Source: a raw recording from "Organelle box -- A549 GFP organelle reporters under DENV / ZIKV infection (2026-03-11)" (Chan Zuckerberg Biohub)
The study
Live A549 human lung adenocarcinoma cells, each well carrying one GFP-tagged organelle marker, were imaged in 3D every 6 hours on a spinning-disk confocal, either uninfected (two wells) or infected with dengue or Zika virus.

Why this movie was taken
It is one of 9 fields from the dengue well (C2) with the LAMP1 marker; the collection allows comparison with Zika (D2) and uninfected (A2, B2) wells. Nobody chose it for what it shows, and it may be uneventful. Left: GFP-tagged LAMP1, a lysosome marker, as a maximum projection that may not span the cells' whole depth. Right: label-free phase of the same field, one plane, reconstructed from brightfield. There are 4 frames, at 0, 6, 12 and 18 h after the first; filming began a few hours after virus was added, exact delay and dose not given. Scale 0.353 µm per pixel. Contrast is fixed, with gamma 0.7 on GFP; the brightest parts can saturate. Bleaching, drift and focus are uncorrected. No channel reports which cells are infected, and cells can move, divide or detach unseen between frames.

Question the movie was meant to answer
Do the amount, brightness or distribution of the LAMP1 signal, or the cells' shape and number, change over 18 h in the dengue-infected well, and does any change differ from the uninfected wells?

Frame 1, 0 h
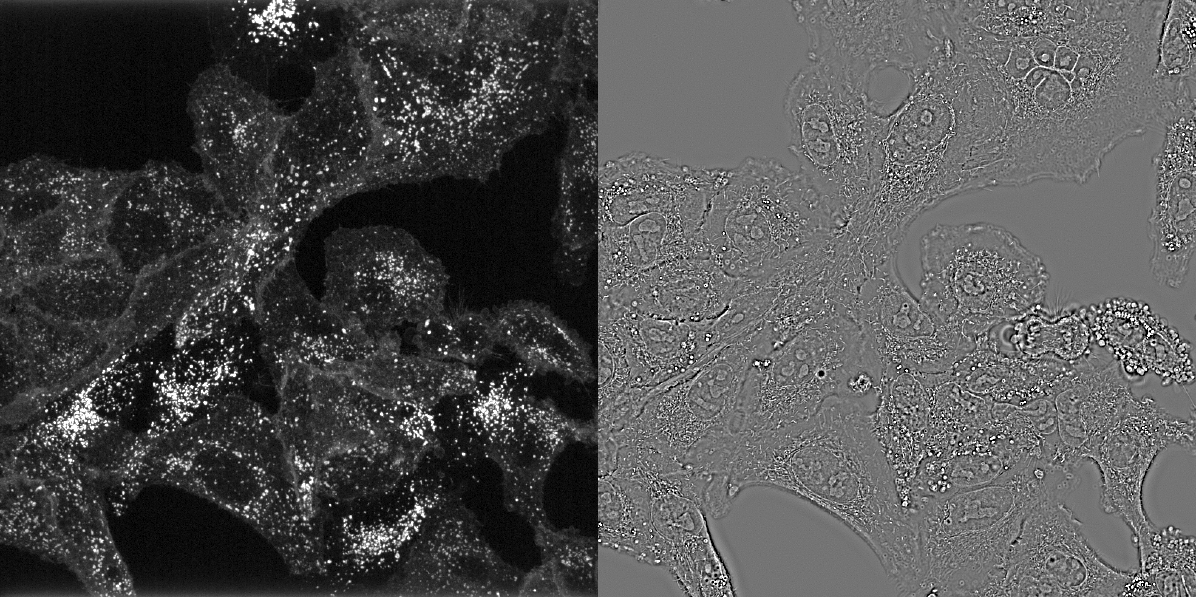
These A549 lung epithelial cells carry GFP-tagged LAMP1, a heavily glycosylated protein of the late endosome and lysosome membrane. LAMP1 travels from the Golgi to lysosomes directly or by way of the plasma membrane [PMC13193097]. Kinesin and dynein then position lysosomes along microtubules, outward or toward the nucleus, as nutrients and stress change [PMC8938454].

Dengue virus meets this system early. In other work it enters by endocytosis, and endosomal acidity triggers its membrane fusion [PMC2592694, PMC2951369]. It then replicates on remodelled ER and alters autophagy and lipid turnover [PMC3185800], so lysosome number, size or position could shift later. The movie can test for that, but it cannot show which cells are infected.

At this first time point most cells are flat, spread and joined in an open sheet, with discrete LAMP1 puncta throughout the cytoplasm. Several cells gather their lysosomes into dense clusters, probably beside the nucleus, while neighbours keep them scattered. Faint LAMP1 also outlines cell edges and fine protrusions, consistent with a surface pool, perhaps enlarged by overexpression. Clusters without that haze suggest uneven expression between cells.

At the edge of the central gap one cell is dividing: in phase it is pinched at the waist, with two chromosome plates about 10 µm apart, as in late anaphase or telophase. Its lysosomes are few, scattered puncta shared between the two halves. The compact neighbour on its right is covered in small spheres outlined by faint LAMP1, which are probably surface blebs; uninfected cells in the same experiment carry similar spheres, so they are not a sign of infection.

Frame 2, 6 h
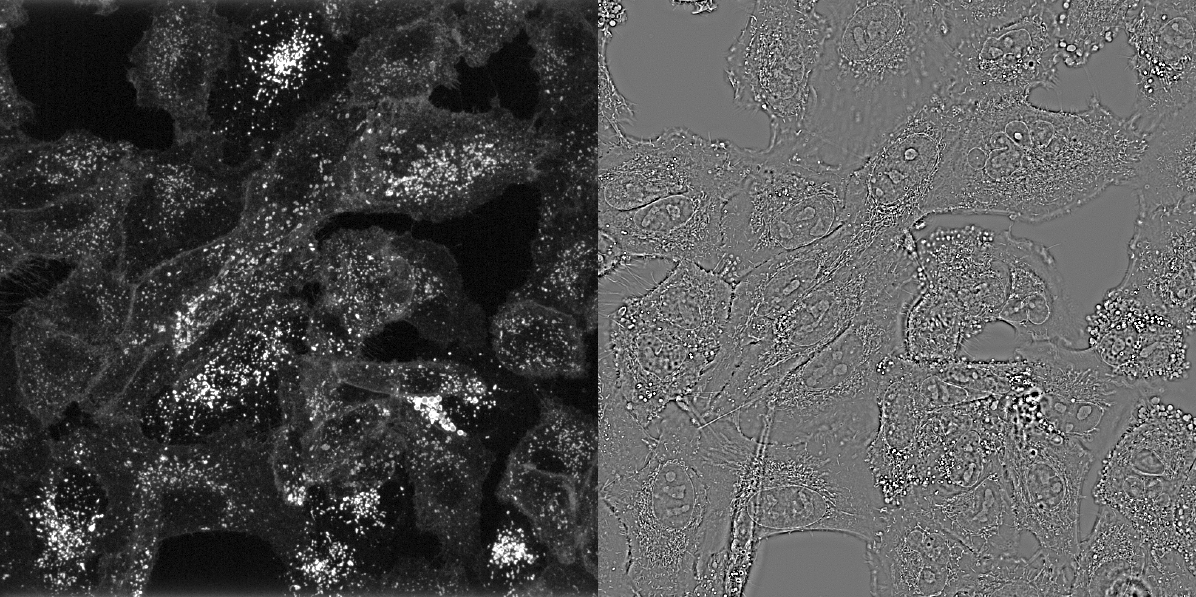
Over these six hours the A549 cells mainly migrate and spread: the open, cell-free area falls from about 20% to 9% of the field as the sheet rearranges around the central gap. Division contributes too, because a cell beside the gap now shows a row of rod-like chromosomes and no nuclear outline in phase, probably a metaphase plate, with its LAMP1 puncta kept outside that zone.

LAMP1 shows no field-wide change in pattern, though puncta are modestly dimmer. Lysosome position changes cell by cell. The large cell above the gap, recognisable by its cluster of unequal nuclei, is narrower, and its once widely scattered LAMP1 puncta now form a dense band beside those nuclei. Retraction of the cell margin or more dynein-driven inward transport could do this. Below it, the formerly clustered cell's place now holds dispersed puncta beside a thin lamella, perhaps two overlapping cells.

Below the gap a chain of swollen, LAMP1-rimmed vesicles, about 2 to 3 µm across, has appeared in what is probably a haze-poor cell, and vacuoles occupy the same place in phase. They are probably enlarged endolysosomes, from fusion, slow membrane retrieval or an undigested load. Coarse granules and surface spheres also stand out on more cells in phase. Infection could contribute, but uninfected cells in this experiment carry similar spheres.

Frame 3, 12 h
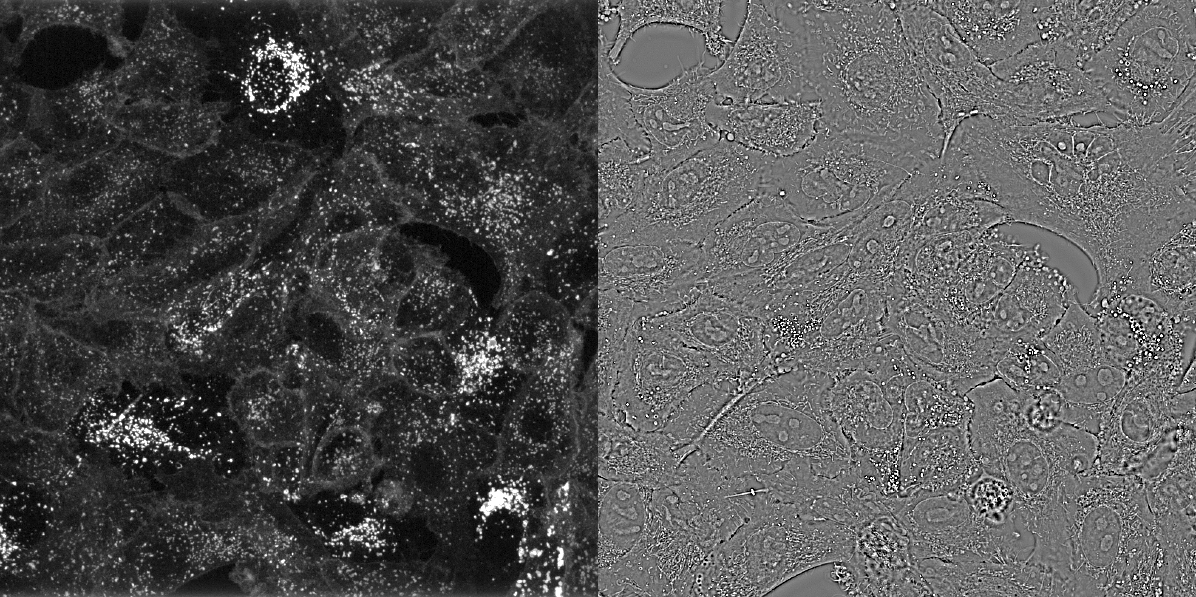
The A549 sheet closes most of its open space over these six hours: cells spread into the central gap, leaving a crescent, the upper-left and lower gaps shrink, and only about 1% of the field is still bare. Migration and spreading explain much of this; division may add cells, although no chromosome plates are visible at this time point. The population is therefore still spreading, with no widespread cell death.

Lysosomes again shift cell by cell. The cell at the upper edge, probably the same one, changes from a compact LAMP1 cluster to a ring around its nucleus. That nucleus has lost its crisp nucleoli and looks mottled, which could be early mitosis or only a different focal level. The large cell above the gap, still identifiable by its clustered nuclei, has spread again and its dense band has loosened. That favours lysosome position following cell shape over lasting, virus-driven clustering.

The chain of swollen, LAMP1-rimmed vesicles below the gap has gone. The nucleus with three round nucleoli that lay beside it now has a dense cluster of mostly small puncta and one vesicle still about 3 µm across. If this is the same cell, lysosome swelling was largely reversed within six hours, by resolution into smaller lysosomes or by loss of the vesicles. Several compact, granular round bodies now lie in the lower sheet; one carries only hazy LAMP1. They may be dying cells or debris, but infection cannot be assigned as the cause.

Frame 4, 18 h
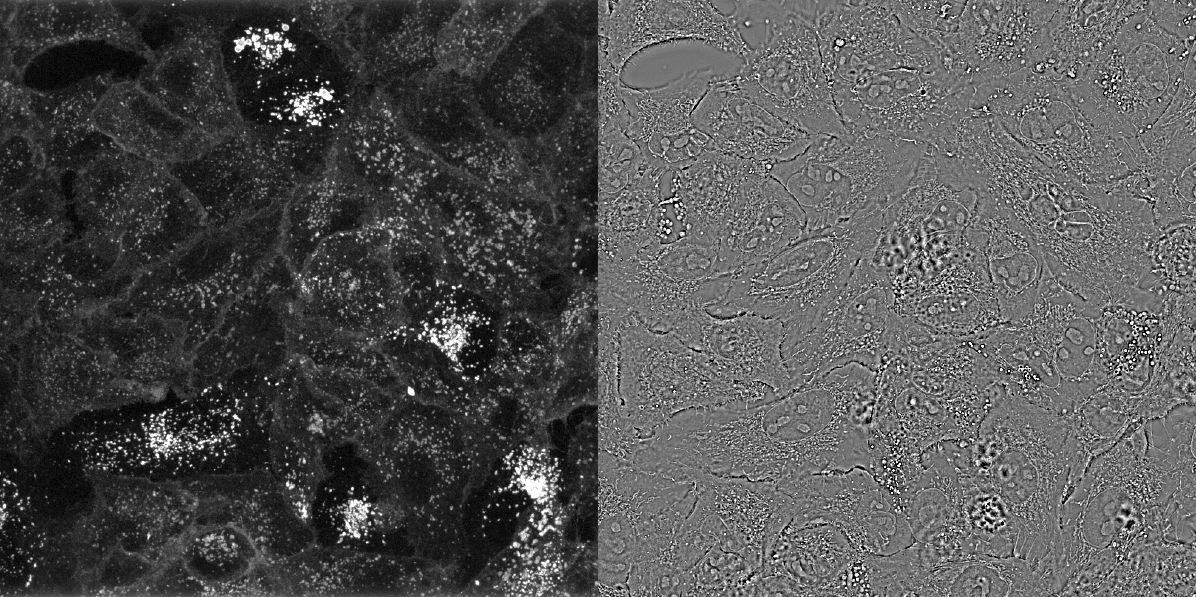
The A549 sheet has now closed its central gap, leaving open space mainly at the upper left, under 1% of the field in all. The cells are still spreading and moving at the end of the movie, without widespread loss.

The upper cell has most likely divided. Its perinuclear LAMP1 ring has become two dense clusters, and in phase two nuclei with re-formed nucleoli lie side by side, separated by a partial boundary line, each with one cluster on its far side. Both daughters would therefore have inherited lysosomes. Division itself fell between frames, so a single cell that became binucleate is not excluded. In the upper cluster some LAMP1-rimmed vesicles now reach 2 to 3 µm, and the largest matches a refractile body in phase, so endolysosomes can swell here in a cell with no other sign of damage.

Below the former gap, the strongly labelled cell with three nucleoli keeps a compact cluster, while another near the lower edge has tightened its own. The large multinucleate cell above holds dispersed, dimmer puncta that look slightly coarser; swelling, fusion or focus could explain that.

Coarse, vacuole-like material now overlies the central sheet in phase without matching bright LAMP1, so it is probably debris or a dying cell rather than expanded lysosomes. Over 18 h, lysosome position varies cell by cell with no uniform shift.

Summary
LAMP1 sits in late endosome and lysosome membranes, so these A549 cells report where their lysosomes lie. Microtubule motors move lysosomes between nucleus and periphery; dengue, in other work, uses endosomal acidity to enter and later alters autophagy and lipid turnover [PMC2592694, PMC3185800]. At 0 h the cells form an open sheet, some with scattered puncta and some with dense clusters, and one cell is in late anaphase or telophase. By 6 h another is probably in metaphase, a chain of swollen LAMP1-rimmed vesicles has appeared below the gap, and the large multinucleate cell above it has narrowed, with its lysosomes gathered in a band. By 12 h that cell has spread and its puncta have loosened, and the swollen chain has gone. The upper cell goes from a cluster (0 and 6 h) to a perinuclear ring (12 h) to two clusters beside two nuclei (18 h), most likely after division. Open area falls from about 20% to 9%, 1% and under 1%. Migration, spreading and division fill the space. A few round bodies suggest limited death.

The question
Partly answered. The sheet becomes confluent without widespread loss, and lysosome position varies cell by cell without one shared direction. LAMP1 puncta dim: outside the saturated cells, median punctum brightness falls about 29% over 18 h, while apparent punctum width does not shrink. Four uninfected fields from both control wells dim by about 24 to 34%, and a second dengue field by about 24%, so this dimming is not specific to dengue; bleaching, or LAMP1 change shared by all wells, could cause it. Saturation could hide dimming in the bright cells. Average LAMP1 signal per cell-covered area falls about 8% here and 9 to 27% in the uninfected fields. Open area also falls in all four uninfected fields, which start sparser (49 to 60% open, ending at 31 to 48%). This dengue field therefore shows no LAMP1 or confluence change that is clearly due to virus, but starting density differs, few fields from single wells were compared and no marker shows infection, so a small or single-cell effect is not excluded.

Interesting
1. Two LAMP1 patterns coexist: bright puncta with little haze, and finer puncta with surface-like haze. Both appear in every frame, and haze-poor bright cells also occur in the uninfected wells, so the pattern does not need virus. Cells may differ in expression or in LAMP1 routing through the plasma membrane. Surface anti-LAMP1 staining and GFP quantification in sorted clones would test it.

2. The large cell above the gap contains several closely packed, unequal nuclei in all four frames. An aborted or multipolar division is likelier than viral fusion, although virus had been present for a few hours before the first frame. I am fairly sure of multiple or deeply lobed nuclei, not of the cause. Nuclear and membrane labels, compared with uninfected wells, would test it.

3. Lysosomes swell transiently in single cells. LAMP1-rimmed vesicles of 2 to 3 µm form a chain at 6 h that is gone by 12 h, and similar ones appear in the upper cell at 18 h. The swelling is clear; its reversal within one cell is probable. Frequent imaging with a dextran load and viral antigen staining would test its cause. Other refractile granules, clear in a right-hand cell at 18 h, lack bright LAMP1 and may be lipid droplets; the spheres on compact cells look more like surface blebs and are common in uninfected wells.

